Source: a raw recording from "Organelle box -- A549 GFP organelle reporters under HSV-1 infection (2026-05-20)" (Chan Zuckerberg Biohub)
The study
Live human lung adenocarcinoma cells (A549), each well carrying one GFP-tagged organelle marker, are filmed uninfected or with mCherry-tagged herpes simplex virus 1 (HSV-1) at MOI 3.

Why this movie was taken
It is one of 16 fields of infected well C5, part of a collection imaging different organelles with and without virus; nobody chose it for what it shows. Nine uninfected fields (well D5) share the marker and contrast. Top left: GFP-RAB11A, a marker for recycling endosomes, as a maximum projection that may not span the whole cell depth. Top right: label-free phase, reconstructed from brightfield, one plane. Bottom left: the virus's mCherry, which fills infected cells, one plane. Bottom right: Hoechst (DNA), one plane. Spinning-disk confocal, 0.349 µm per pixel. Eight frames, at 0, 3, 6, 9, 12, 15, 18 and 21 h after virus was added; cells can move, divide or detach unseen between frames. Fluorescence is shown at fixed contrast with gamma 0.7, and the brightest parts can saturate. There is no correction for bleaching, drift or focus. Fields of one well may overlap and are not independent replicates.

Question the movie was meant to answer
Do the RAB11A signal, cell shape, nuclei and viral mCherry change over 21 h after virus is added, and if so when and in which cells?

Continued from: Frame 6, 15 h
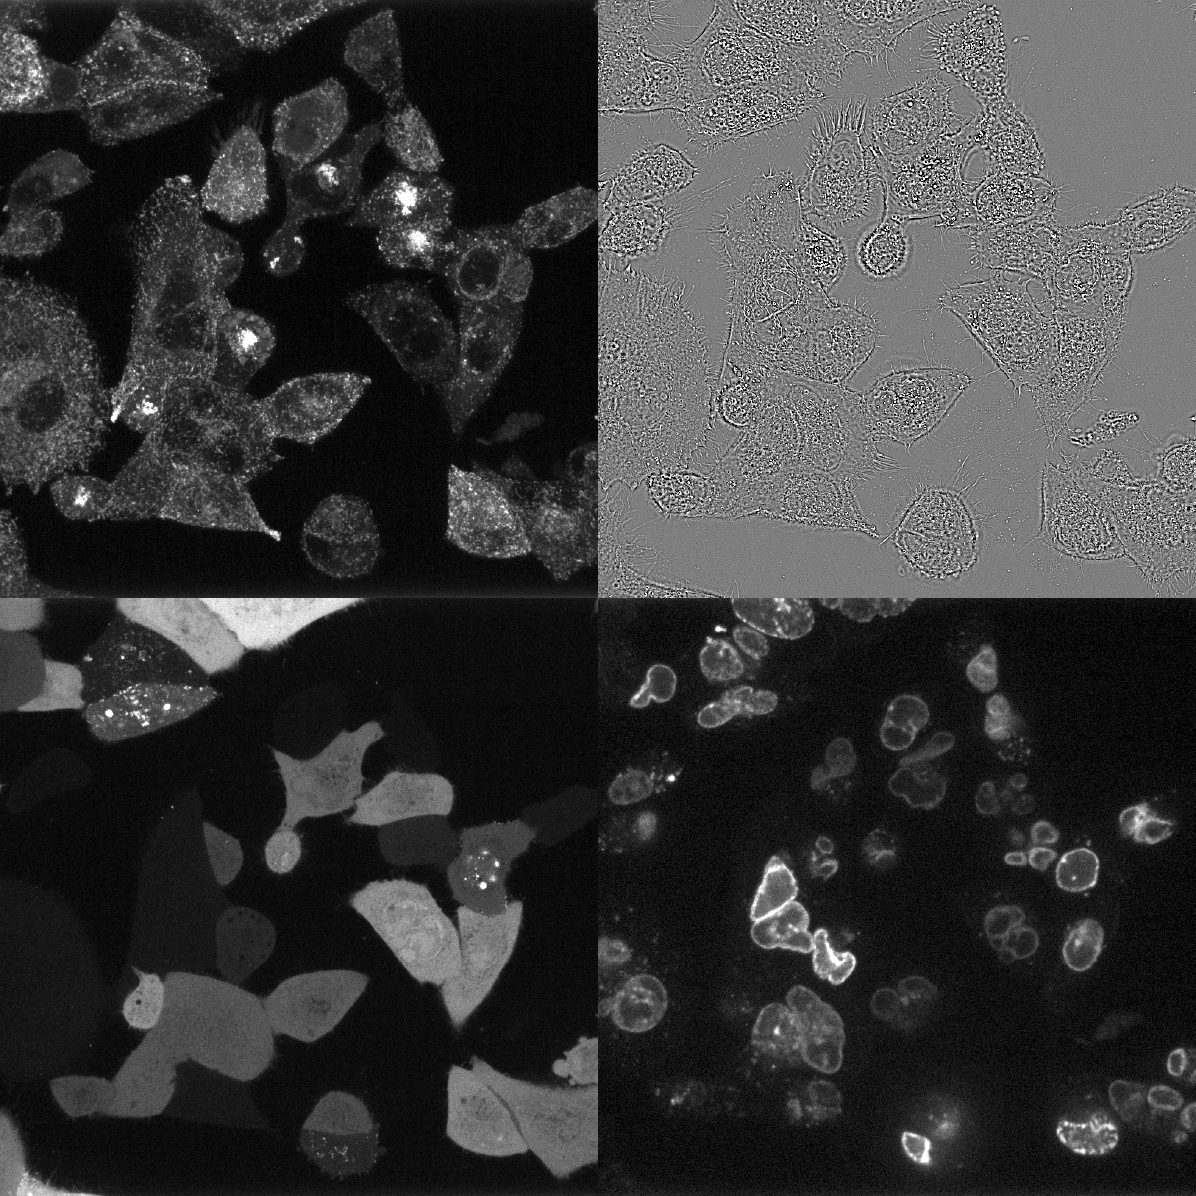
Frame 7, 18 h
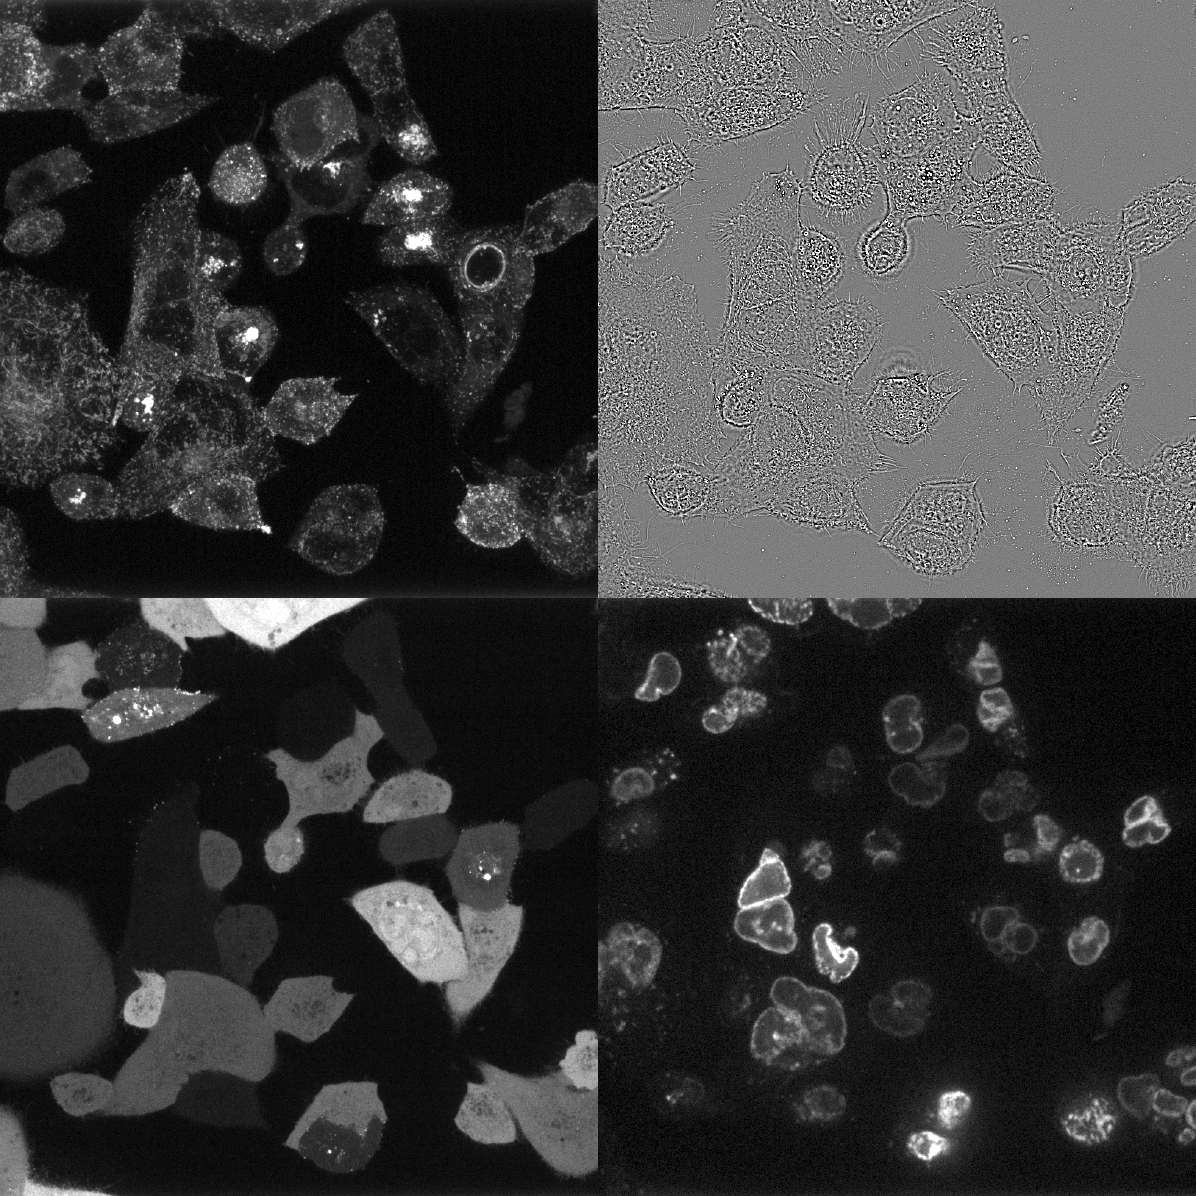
Late-infected cells are catching up, and RAB11A endosomes are now reorganising in more than one way. The large flat left cell is clearly brighter in mCherry. Two rimmed nuclear bodies seen in it at 15 h are replaced by one lobed mass with stained strands inside, probably because they now lie together. Its scattered RAB11A puncta have become short curved threads throughout the cytoplasm, with a fainter version in the lower-centre joined cell. Endosome tubulation or alignment along microtubules could explain this, perhaps from disturbed membrane fission or transport. A flat uninfected cell can also show some fine threads at this time, so the pattern is not uniquely viral.

Elsewhere, new clumps appear in a weakly positive upper-right cell and a small cell beside the tall central one, so clumping still spreads without needing high mCherry. In a right-hand positive cell, RAB11A signal around the nucleus has sharpened into a bright ring, possibly tightly packed perinuclear membrane.

The upper-right pair now shares faint, even mCherry around two nuclei, whereas only the lower cell was visibly positive at 15 h; fusion is possible, but so is independent expression. The contracted cell on retraction fibres has rounded further, with no clear mCherry in the imaged plane.

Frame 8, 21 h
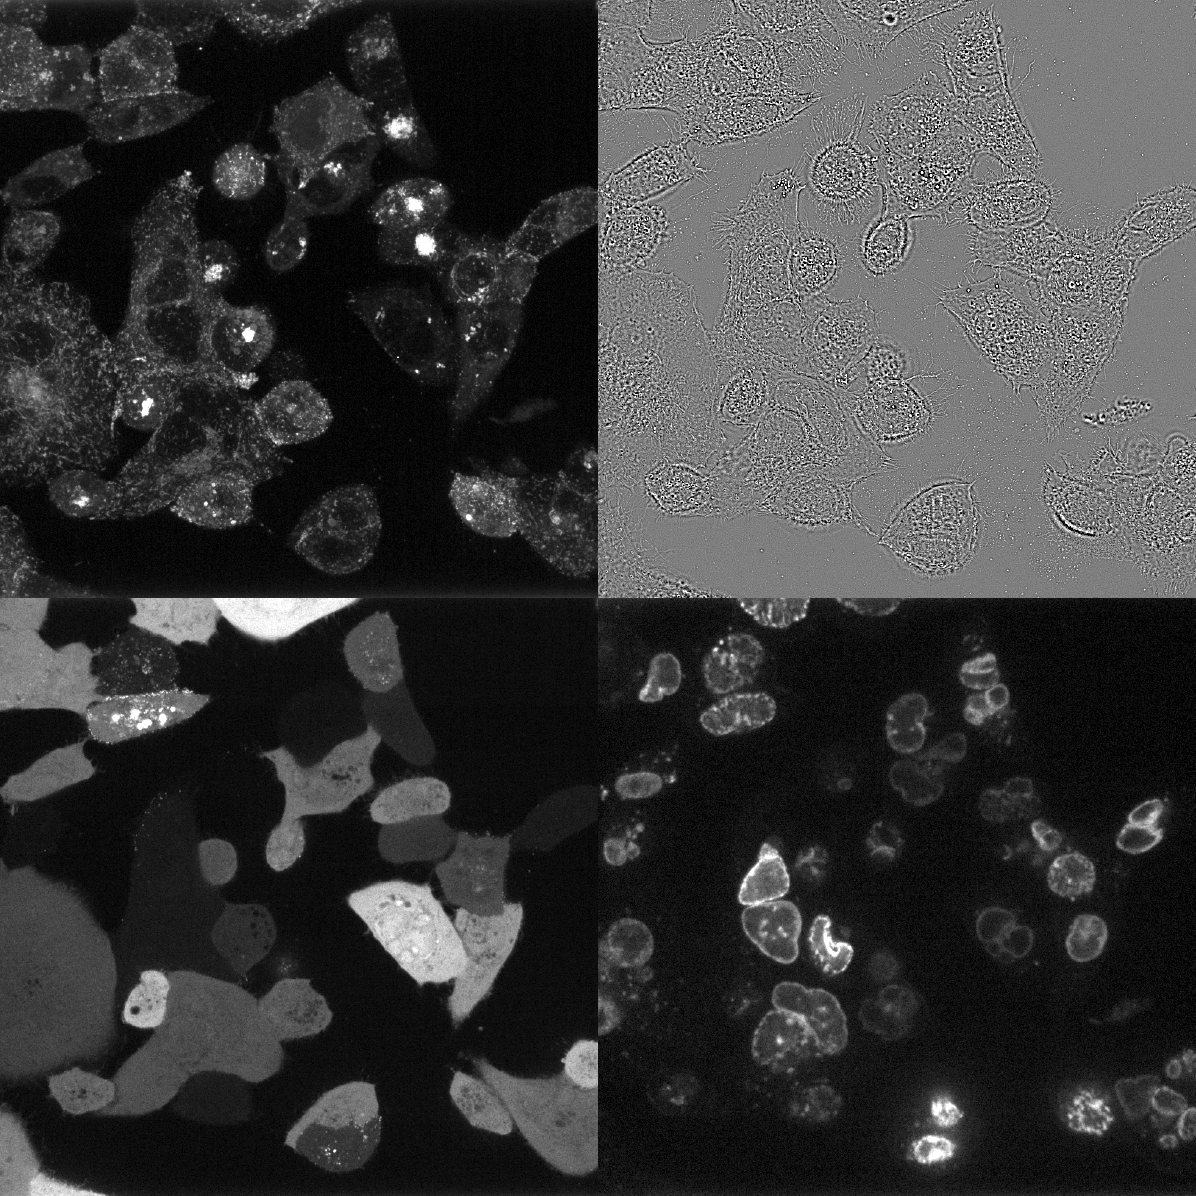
The infected island is now diverging cell by cell more than spreading infection. In the upper-right pair, the upper cell has brightened in mCherry and meets its dimmer partner at a sharp border, so their equal levels at 18 h probably came from separate expression rather than shared cytoplasm.

RAB11A endosomes continue to remodel, but not all inward. Of the two stacked cells right of the upper centre, the lower has a tighter clump, while the upper keeps bright spots around a smaller one. In the large left cell, the threads are less distinct. A haze beside its nucleus, present since 0 h, now stands out more, about twice the cell's median level, mainly because the surrounding signal has dimmed. The bright perinuclear ring has largely dispersed into a thin outline and puncta while that nucleus lost more of its rim and became speckled, so the ring was transient, or partly lost to focus.

mCherry accumulations have enlarged in the upper-left spindle cell, and mCherry-excluding vacuoles are larger in two central cells, suggesting late stress. The rounded cell on retraction fibres still shows no clear mCherry, but its nucleus has almost left the imaged plane, so it is no longer a firm negative.

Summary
HSV-1 reprograms these A549 cells one by one. RAB11A recycling endosomes normally return membrane to the cell surface, and at 0 h they are scattered puncta in a flat, joined island. By 3 h cells retract, before detectable mCherry. At 6 h the virus's mCherry appears in a few cells. It fills more than a dozen by 9 h and reaches the large flat left cell only at 15 h, so expression is strongly staggered even at MOI 3. Host chromatin moves to the nuclear rim from 6 h, probably pushed by viral replication compartments, as in other cells (PMC6832731). From 9 h some neighbours appear to fuse. From 12 h RAB11A gathers into bright juxtanuclear clumps in some cells, mostly tightest from 15 h, while other cells stay punctate. At 18 h the left cell's endosomes form threads that fade by 21 h. Cells end spread to rounded, mostly mCherry-positive. Collection near the centrosome could explain the clumps, but no centrosome, microtubule or envelopment marker tests it. In HSV-1-infected fibroblasts early endosomes also gather beside the nucleus, yet microtubules detach from the centrosome (PMC7948757), and HSV-1 assembly in epithelial cells is described as dispersed (PMC11265375).

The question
Yes, with limits. mCherry rises from 6 h, with late responders at 15 h. Shape changes first, by 3 h, including cells without mCherry. Cell cover falls from 79% to 45% by 21 h, while three uninfected fields fill to 94% or more and contain dividing cells. Nuclear rims appear from 6 h, usually in mCherry-positive cells: at 18 h about 27 of 68 nuclei in three infected fields scored as rimmed, against 4 of 127 uninfected. RAB11A clumps from 12 h in a subset, including weak positives, so clumping does not track mCherry level. At 15 to 21 h, three infected fields held 0 to 8 large bright clumps per frame and three uninfected fields none. The contrast ties these changes to the infected well, but it is one well against one, with fields that are not independent. Threads are less specific, since a flat uninfected cell shows some. Dimming, focus and the single-plane mCherry and Hoechst limit comparisons.

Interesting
First, a nucleus bends around a RAB11A clump. In the small cell beside the tall central one, the nucleus is a smooth oval at 6 h, the clump appears at 12 h, and a deep hollow holds the clump from 15 to 21 h. The hollow therefore formed during infection, which argues against an old fold. The order is fairly sure, but whether the clump shapes the nucleus is not; late HSV-1 nuclei are often indented in fibroblasts (PMC7948757). Centrosome and viral glycoprotein staining, with nocodazole, would test it.

Second, some neighbours may fuse while others do not. Joined outlines with even mCherry appear in the tall central cell at 9 h, at lower centre at 12 h and right of centre at 15 h. Yet a lower-margin pair and the upper-right pair end with sharp mCherry borders, and a bridged pair stays unequal to 21 h. Moderately sure, since overlap is not excluded. Mixed differently labelled cells, a membrane dye and glycoprotein B-deficient virus would test fusion.

Third, chromatin may break up late. Nuclei in right-hand and lower-right positives go from rims at 12 or 15 h to speckles by 18 to 21 h. This could reflect chromatin remodelling or cell death. Moderately sure, since focus may contribute. Z-stacks with ICP8 and a caspase reporter would separate these.

